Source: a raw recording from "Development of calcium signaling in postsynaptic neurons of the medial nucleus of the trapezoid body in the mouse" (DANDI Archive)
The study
The authors image calcium in neurons of the mouse medial nucleus of the trapezoid body (MNTB), an auditory brainstem relay whose glycinergic neurons are each driven by a giant glutamatergic synapse, the calyx of Held. Slices come from mice aged one day to three weeks, spanning hearing onset at about day 12, and receive transmitter receptor agonists or trains of electrical stimuli.

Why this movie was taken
It is one of many recordings across ages and agonists, and was not chosen for what it shows. AMPA, an agonist of AMPA-type glutamate receptors, was applied to a slice from a postnatal day 21 mouse (sex unknown). Dose and application time are not stored. Widefield GCaMP fluorescence brightens as calcium rises. Left: fluorescence at fixed contrast, not bleach-corrected. Right: dF/F against the first 40 s, roughly bleach-corrected, -7.6% (black) to +22.9% (white), dark grey none. There, paired light and dark edges suggest movement, slowly darkening cells may be bleaching, and bands or uniform shifts may be optical. Motion is uncorrected. 100 frames, 0 to 594.9 s, about 6 s apart (every second raw frame, 4x4 binned). Scale not recorded; the picture may be rotated or mirrored.

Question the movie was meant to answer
Does fluorescence in MNTB cells change when AMPA is applied at this age, and if so when, where and for how long?

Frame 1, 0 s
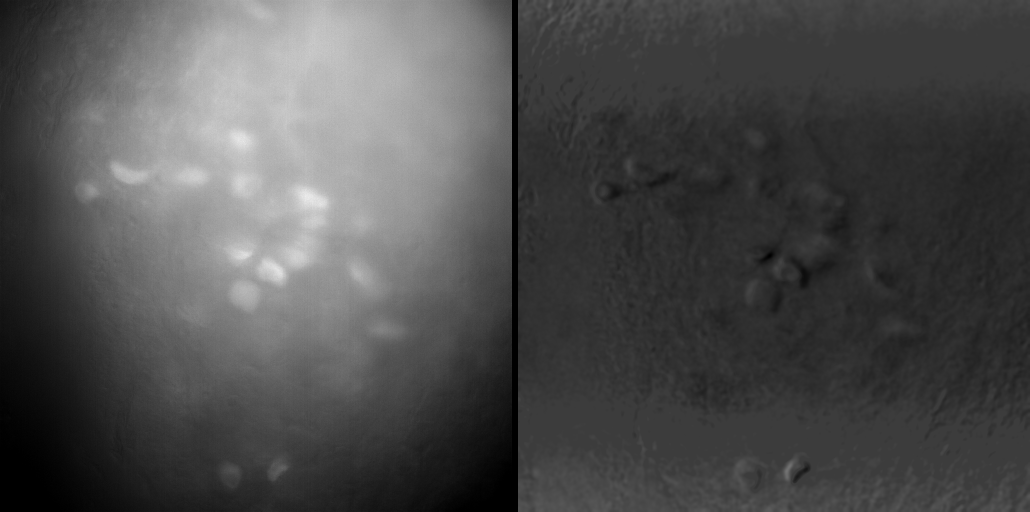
The principal neurons of the MNTB are at rest or close to it, with no cell standing out as calcium-loaded relative to its own baseline. Each of these glycinergic neurons normally receives one calyx of Held, whose glutamate opens AMPA receptors on the soma. The resulting sodium current fires the cell, which inhibits other auditory brainstem nuclei. Calcium can enter through voltage-gated channels, through AMPA receptors lacking edited GluA2, or through NMDA receptors, and pumps and exchangers then clear it. Bath AMPA bypasses the calyx's release machinery, so it asks how strongly the cell's own receptors can raise calcium at P21, about nine days after hearing onset.

Roughly fifteen to twenty GCaMP-expressing somata stand out, most in a loose central cluster and two set apart. Some are rounded and others crescent-shaped, probably because GCaMP is excluded from an off-centre nucleus or only part of the soma is in focus. Their raw brightness mixes expression, depth and resting calcium, so brighter cells need not be more active. Diffuse glow probably comes from out-of-focus cells and neuropil. The dF/F is near zero, as expected inside the reference period, and the paired light and dark rims around several somata indicate slight tissue movement rather than calcium signals.

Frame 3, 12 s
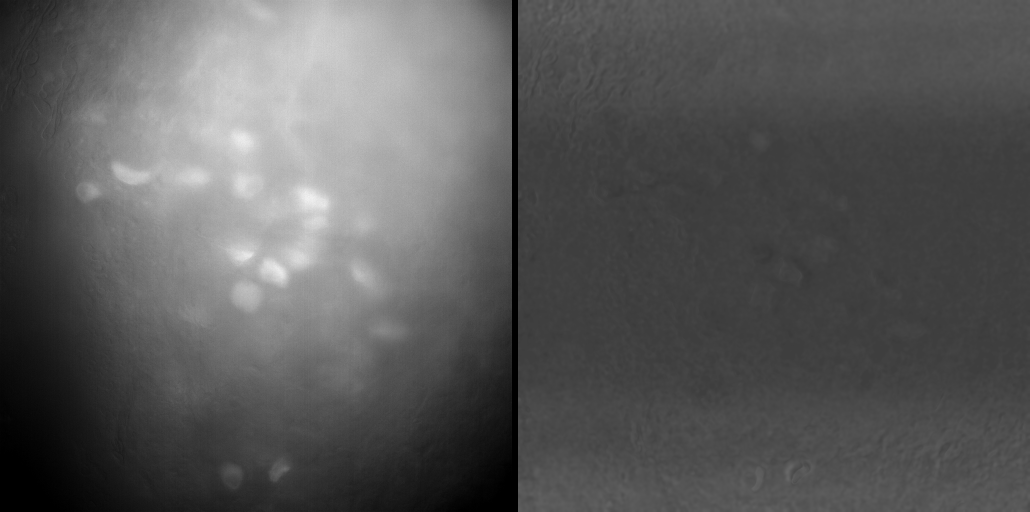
The MNTB neurons stay at their baseline over these 12 s, with no soma gaining fluorescence as it would if AMPA receptors had depolarised it and opened calcium channels. A few central somata that began marginally above their surroundings in dF/F instead fade toward them. That could be GCaMP bleaching in strongly expressing cells, residual movement or a very small fall in calcium, and the change is too slight to tell which.

The light and dark rims around the somata weaken together as the cells shift slightly, so the slice is probably settling toward its average reference position, supporting the earlier movement reading. The slight lift across the field includes areas without somata, so it is probably optical.

Because these frames help define the baseline, a flat dF/F shows only that calcium is steady, not that it is low. The cells show no sign yet of responding to agonist, whether or not it has reached them.

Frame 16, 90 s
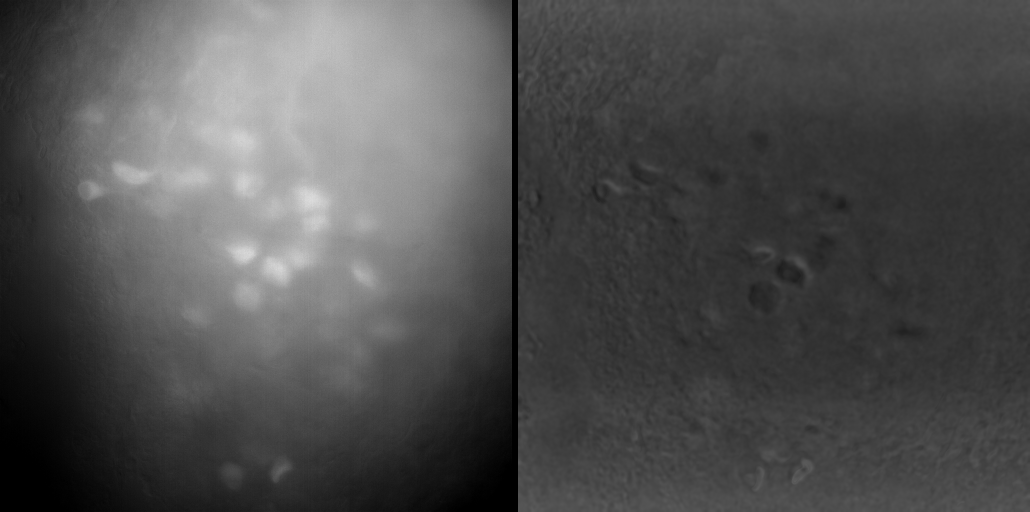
The MNTB neurons still show no AMPA-like calcium rise up to 90 s. No soma brightens as a whole, and the cells keep the same rank in raw brightness. Either the agonist has not reached them, or its effect on calcium is too small to detect here.

Several central somata and an outlying elongated one instead fall slowly below baseline, faintly from about 36 s and clearly by 66 s. Bleaching of GCaMP in strongly expressing cells probably contributes, since a rounded soma darkens fairly evenly. Its neighbour has a dark body with a light rim on one side, which points to displacement. The uppermost central soma also blurs while fainter cells become easier to see, so the slice has probably shifted in depth as well. A small fall in resting calcium cannot be excluded.

The slice therefore did not settle as I suggested at 12 s, but kept drifting past its reference position.

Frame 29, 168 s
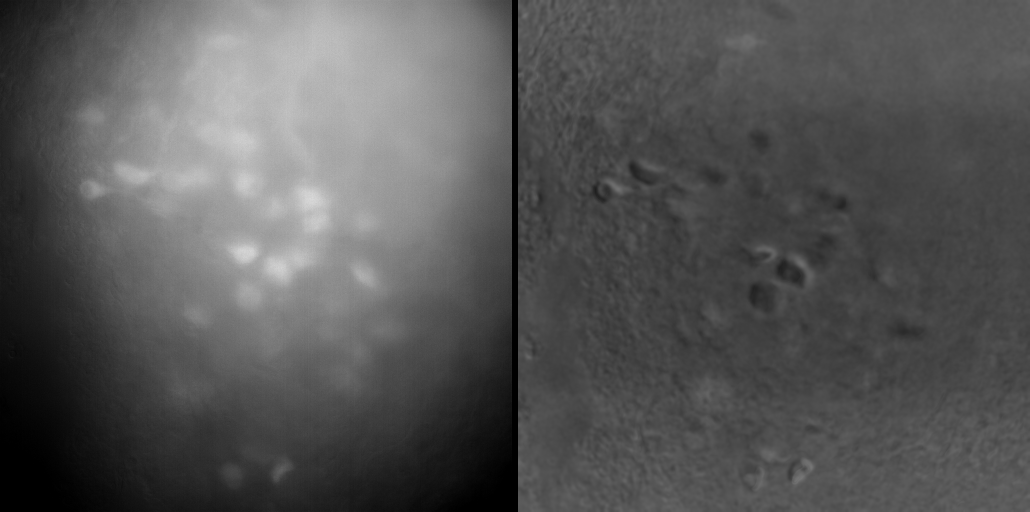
Most MNTB neurons still show no calcium rise, but three small structures away from the core of the cluster brighten at 168 s, the first hint of a response. The clearest is an elongated one near the edge of the field. It is absent at 156 s, barely lifts at 162 s and at 168 s has gained about 1.4% against nearby tissue, in both raw fluorescence and dF/F. Two blurred ones on and beyond the far flank of the cluster gain about half a percent. None has a matching dark edge and the slice hardly moves meanwhile, so displacement explains them poorly. They could be cells or processes whose calcium has risen abruptly, perhaps the first to be depolarised by AMPA. Spontaneous events would look similar, though three within one interval make coincidence less likely.

The central somata instead deepen their earlier deficits slightly, then largely hold them, with the same light rims, which fits bleaching plus lasting displacement. The field also lifts faintly by 168 s, by much the same fraction in the cluster and in the corners, so that lift is probably optical. If AMPA is arriving, neighbouring somata should brighten next.

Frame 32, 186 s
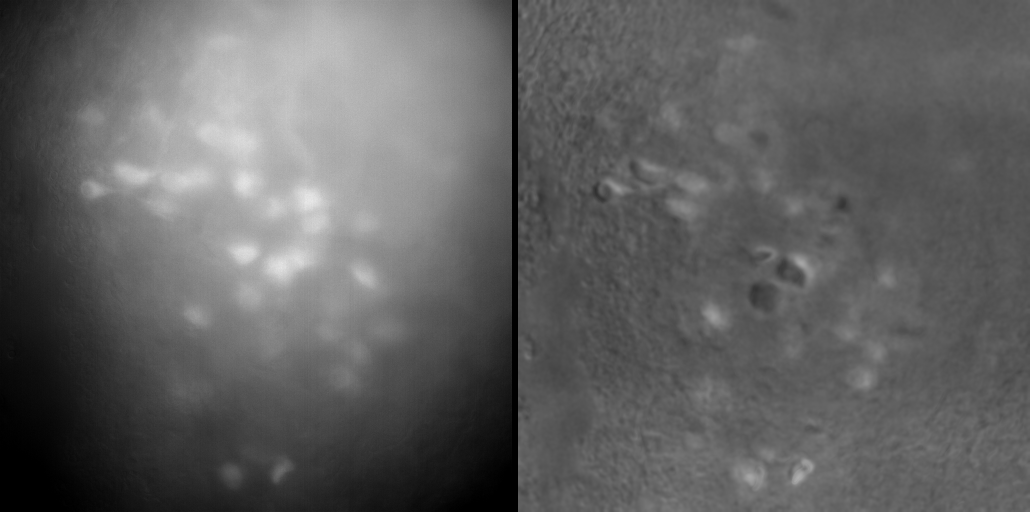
Many MNTB neurons now raise their calcium nearly together, the first convincing AMPA-like response in this movie. At 174 s the cell below the cluster, several far-flank cells, the elongated row, a central soma and the more angular of the two set-apart cells all brighten within one 6 s interval. The cell below the cluster goes from about 8% to 12% above its surroundings in that step. By 180 s the rounder set-apart cell and others across the group have joined, and nearly all stay bright at 186 s. Rises without matching dark edges, while the slice holds still, are poorly explained by drift.

AMPA has probably reached the slice and is depolarising these cells, opening voltage-gated calcium channels, perhaps with some entry through GluA2-lacking receptors. The spread of onsets over about 12 to 18 s may reflect uneven agonist penetration or different receptor density. Excitation by other AMPA-activated cells is also possible.

Two central somata stay dark, so they respond weakly or bleaching and displacement mask their rise. The structures seen at 168 s stay bright, which makes early responders more plausible. A faint lift also grows between the cells, by 186 s about two to five times larger around the cluster than in the upper corners. That distribution suggests out-of-focus cells and neuropil joining the rise.

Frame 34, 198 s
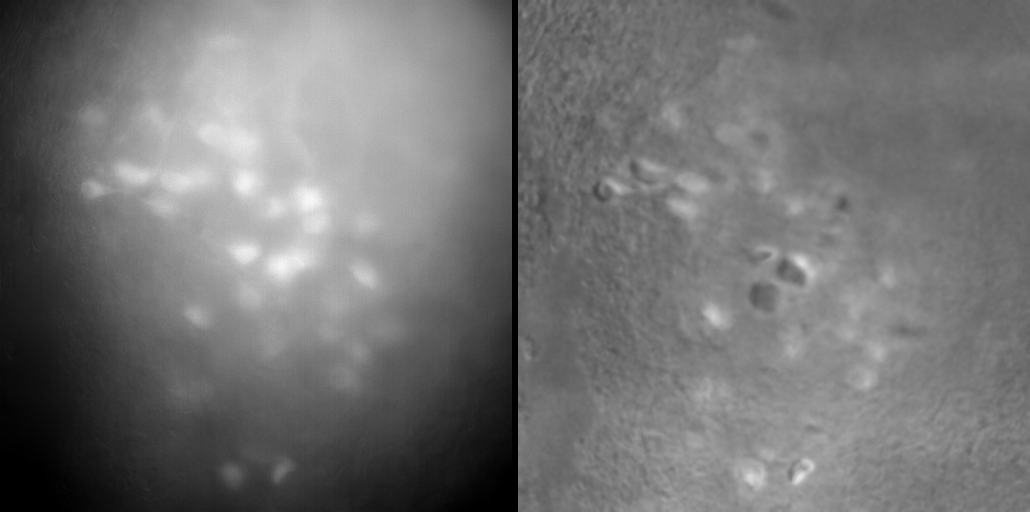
The MNTB response is still building through 198 s, in single cells and in the tissue between them. A faint cell on the lower side of the cluster, between the bright cell there and the far flank, joins gradually from 186 s, and one far-flank cell keeps gaining contrast. The bright cell below the cluster also still pulls slightly further above its surroundings. Other far-flank cells and the more angular set-apart cell already lose contrast, so responders follow different time courses.

In cells that hold steady, calcium entry is probably close to balanced by pumps and exchangers. AMPA desensitises its receptors strongly in other preparations, so a small residual current, continued firing or slow clearance could sustain the rise. These frames cannot separate them.

Two different changes overlap between the cells. A dim band crosses the upper and lower field at 192 s and reverses by 198 s, as an optical change would. A broad lift centred on the responding cluster instead grows steadily through both frames. Its place and timing, shared with the somata, suggest calcium rising in out-of-focus cells and neuropil, with their light scattered through the tissue. A DHPG recording from the same animal shows such bands but no cluster-centred lift. An AMPA-induced change in scattering or autofluorescence remains possible. The two central somata stay darker than their surroundings.

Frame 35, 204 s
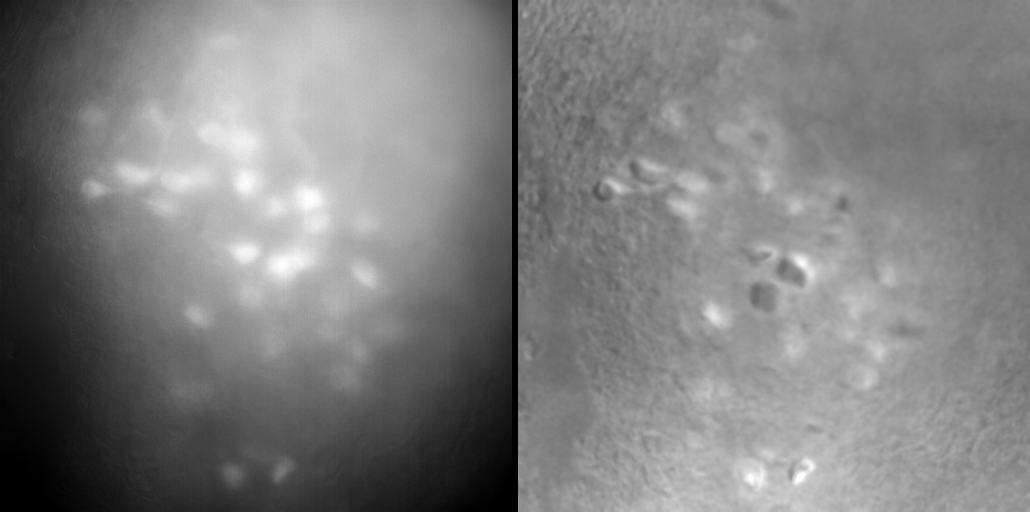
The MNTB response keeps growing at 204 s, mainly as a diffuse rise across the nucleus, while the responding somata stay bright. The cell below the cluster, its far-flank counterparts and the rounder set-apart cell all gain fluorescence, and the tissue around them gains a similar fraction. Their unchanged contrast does not mean that their own calcium has stopped rising, because a brightening background hides a further somatic increase.

The lift between cells is strongest over and below the cluster and weaker at the field's upper corners and outer edge. Cell-free areas share it, but in widefield imaging out-of-focus cells and neuropil add strongly to any patch of tissue [PMC5823956]. A lift that is centred on the responders and began with them is therefore probably part of the AMPA response, with a smaller field-wide optical change added.

About 24 to 30 s after most of these cells joined, the population signal is still climbing. This suggests continuing calcium entry rather than one brief transient. The two central somata still show deficits, and the unchanged light rim on one fits lasting displacement rather than a response.

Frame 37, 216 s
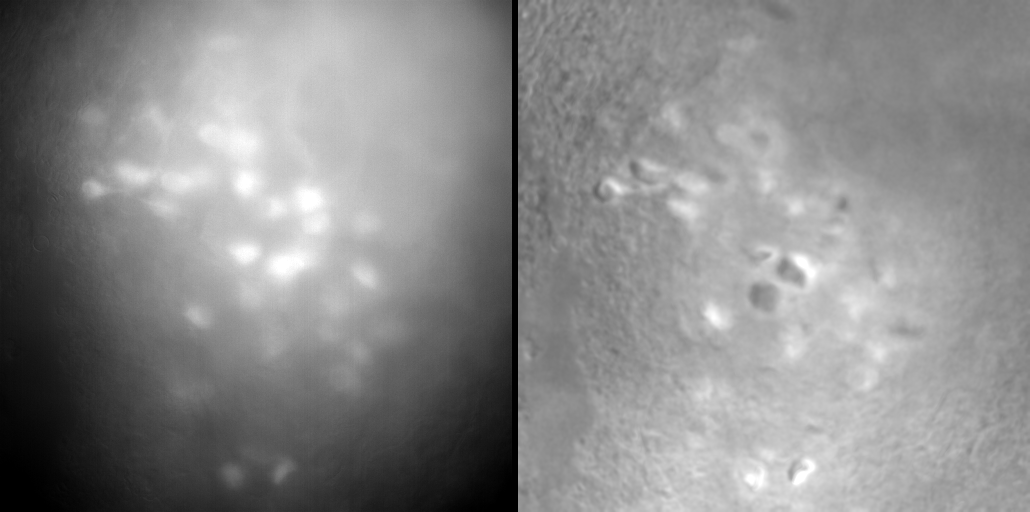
The MNTB population signal is still climbing at 216 s, but individual neurons now diverge. The bright cell below the cluster stays prominent and the outer end of the elongated row brightens further, whereas some far-flank cells, including the rounded lowest one, and both set-apart cells lose contrast with their surroundings. No new soma clearly joins.

Part of that lost contrast comes from the tissue between cells, which keeps lifting, but these far-flank cells lose more than the brighter background accounts for. Pumps and exchangers may therefore be overtaking calcium entry sooner there, perhaps because those cells' AMPA receptors desensitise more or they fire less. A slight slice movement contributes to the dark edge beside one fading cell and to the uneven set-apart cell.

The lift remains centred on the cluster, with tissue among the somata now about 12% brighter than just before the response and much less change at the field's margins. Diffuse calcium elevation in out-of-focus cells and neuropil is still its best explanation. The rounded central soma keeps fading slowly against its surroundings, while its neighbour keeps a displacement-like rim.

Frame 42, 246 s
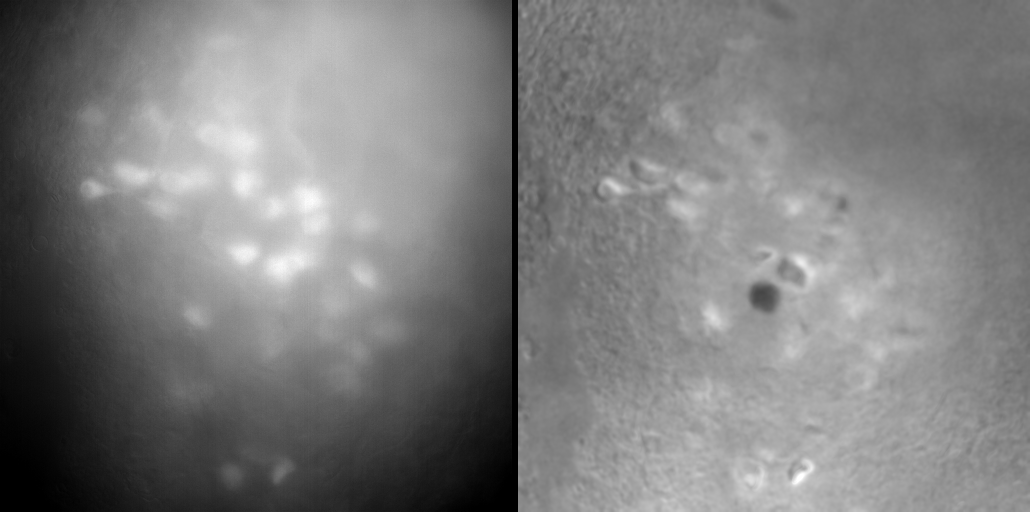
One MNTB neuron loses its visible indicator while the calcium response of the others passes its peak. The rounded central soma, slightly brighter than its surroundings until 216 s, fades abruptly from 222 s and by 246 s no longer stands out in raw fluorescence. Most of its remaining contrast goes within about 20 s. Its immediate neighbours keep their brightness and outline, so neither sideways movement nor a focus change explains it well. Sudden leakage of GCaMP through a ruptured membrane is the likeliest cause, with strong acid quenching or a profound calcium fall less likely. AMPA overload may have triggered it, but the cell was already fading before the response, and a soma in a DHPG recording from the same animal vanishes in much the same way. AMPA is therefore not required.

The diffuse signal over the cluster and the brightest responders peak at about 222 s, then decline. By 246 s roughly a third of the rise in the tissue between cells has gone, and the cell below the cluster, its far-flank counterparts and the set-apart cells have dimmed too, though several remain above their surroundings. Pumps and exchangers are probably overtaking calcium entry, through receptor desensitisation, reduced firing or agonist washout. A brief slice movement at 228 s adds some apparent change.

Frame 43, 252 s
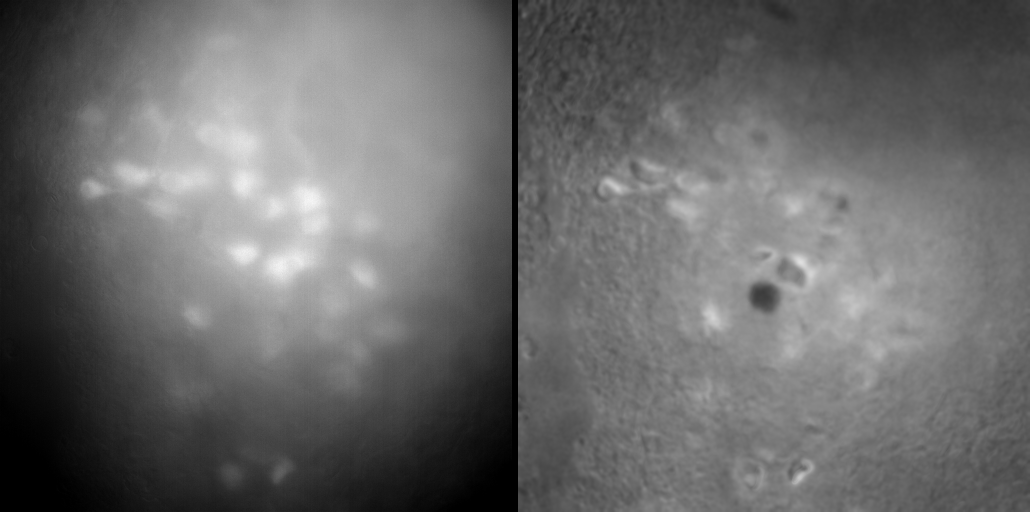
The responding MNTB neurons keep most of their remaining calcium elevation over these 6 s, so their recovery is slow and shows no sudden step. The bright cell below the cluster, its fainter counterparts on the far flank and the elongated row all dim in dF/F, but the tissue around them dims by a similar amount and they still stand out. The rounder set-apart cell looks duller because it lies in a dim band, yet its contrast with nearby tissue remains above its pre-response level.

The surrounding dimming is strongest above and below the cluster and weaker across its middle. This broad band crosses areas without somata, as it did at 192 s, so it is probably optical, and the absolute fall cannot be read as calcium clearance. The middle of the field, outside the band, keeps its cluster-centred lift.

The place of the rounded central soma remains evenly dark and sharply outlined in dF/F because this view still compares it with the filled cell of the first 40 s. In raw fluorescence the soma has merged into the surrounding glow, and its loss is almost over, as expected once most soluble GCaMP has left.

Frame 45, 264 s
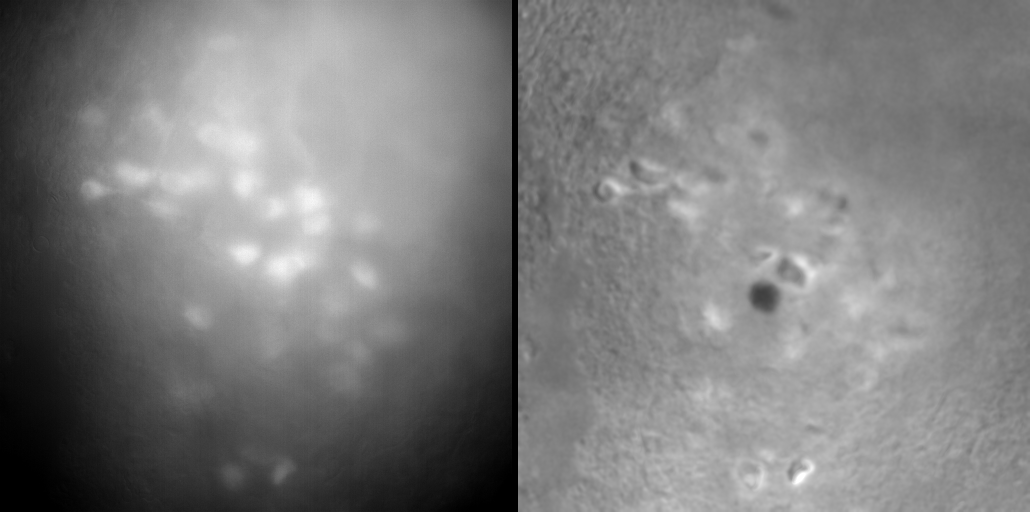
The responding MNTB neurons continue their slow, partial recovery. The fainter cells on the far flank stand out less by 264 s, several of them almost back to their pre-response contrast, while the bright cell below the cluster still clearly exceeds it. Calcium removal is probably still slightly outpacing entry more than 80 s after most cells joined, with the pace differing between cells. The tissue above and below the cluster brightens where it had just dimmed, and that rapid reversal across areas without somata supports an optical cause for the band.

The outermost cell of the elongated row gains a dark edge opposite its light one, so the slice has shifted slightly sideways. When the cell is followed through this shift it is still about 3% brighter, relative to nearby tissue, than before the response. Its rise is therefore real and only its edges are displacement.

The rounded central soma is no longer distinguishable in raw fluorescence and stays so. Its loss has levelled off because little of its own signal is left, which supports release of GCaMP over a temporary calcium fall.

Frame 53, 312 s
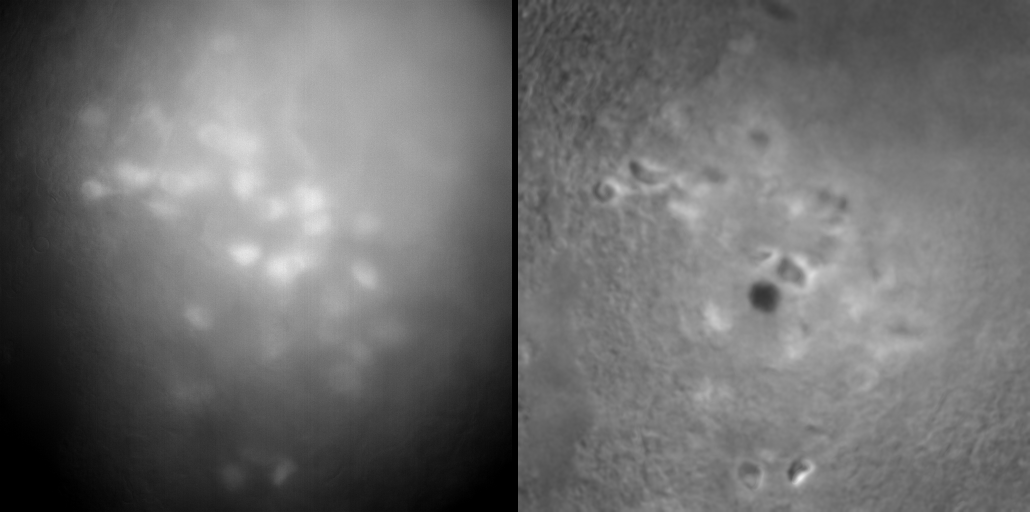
The MNTB neurons keep recovering slowly and unevenly, with no new recruitment. The bright cell below the cluster, the late-joining cell near it and one far-flank cell still exceed their pre-response contrast at 312 s, more than two minutes after the response began. Most other far-flank cells are back near it. Calcium removal is therefore probably only slightly ahead of entry in some cells and has finished the job in others. The diffuse lift over the cluster has also fallen to about half its peak, in step with this recovery.

The rounder set-apart cell returns almost exactly to its pre-response contrast by 312 s when followed as the slice shifts. Its dark centre and light rim in dF/F come from displacement rather than a calcium undershoot. Bright somata on the upper side of the cluster darken slightly against their surroundings, so bleaching or a depth shift continues in strongly expressing cells.

The rounded central soma has not reappeared, so whatever emptied it has not reversed. The late dimming above and below the cluster again looks optical.

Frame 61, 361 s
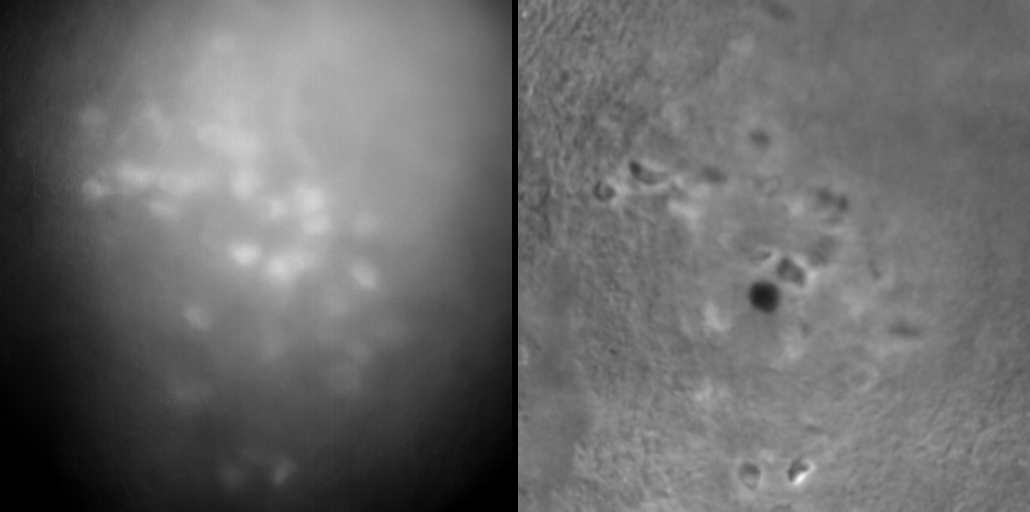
The MNTB neurons continue their slow, uneven recovery, and no new cell joins. The bright cell below the cluster and the inner, lower part of the elongated row still exceed their pre-response contrast by about 2% at 361 s, about three minutes after the response began. They do so even when followed through the slice's sideways shift, so calcium entry or slow clearance may still sustain part of the rise, or a depth shift may be bringing these cells nearer focus. Most far-flank cells and the rest of the row are back at or below their pre-response contrast. The diffuse lift over the cluster has shrunk to about a fifth of its peak.

Several bright somata on the upper and far sides of the cluster darken slightly more, without new light edges. Calcium removal alone explains a return to baseline, not a fall below it, so bleaching or GCaMP loss is probably adding to the decline, with a depth shift also possible.

The vacated place of the rounded central soma shows no change of its own; its apparent deepening by 361 s follows the dimming around it. The dim bands above and below the cluster reverse rapidly, most clearly at 337 s, and so look optical.

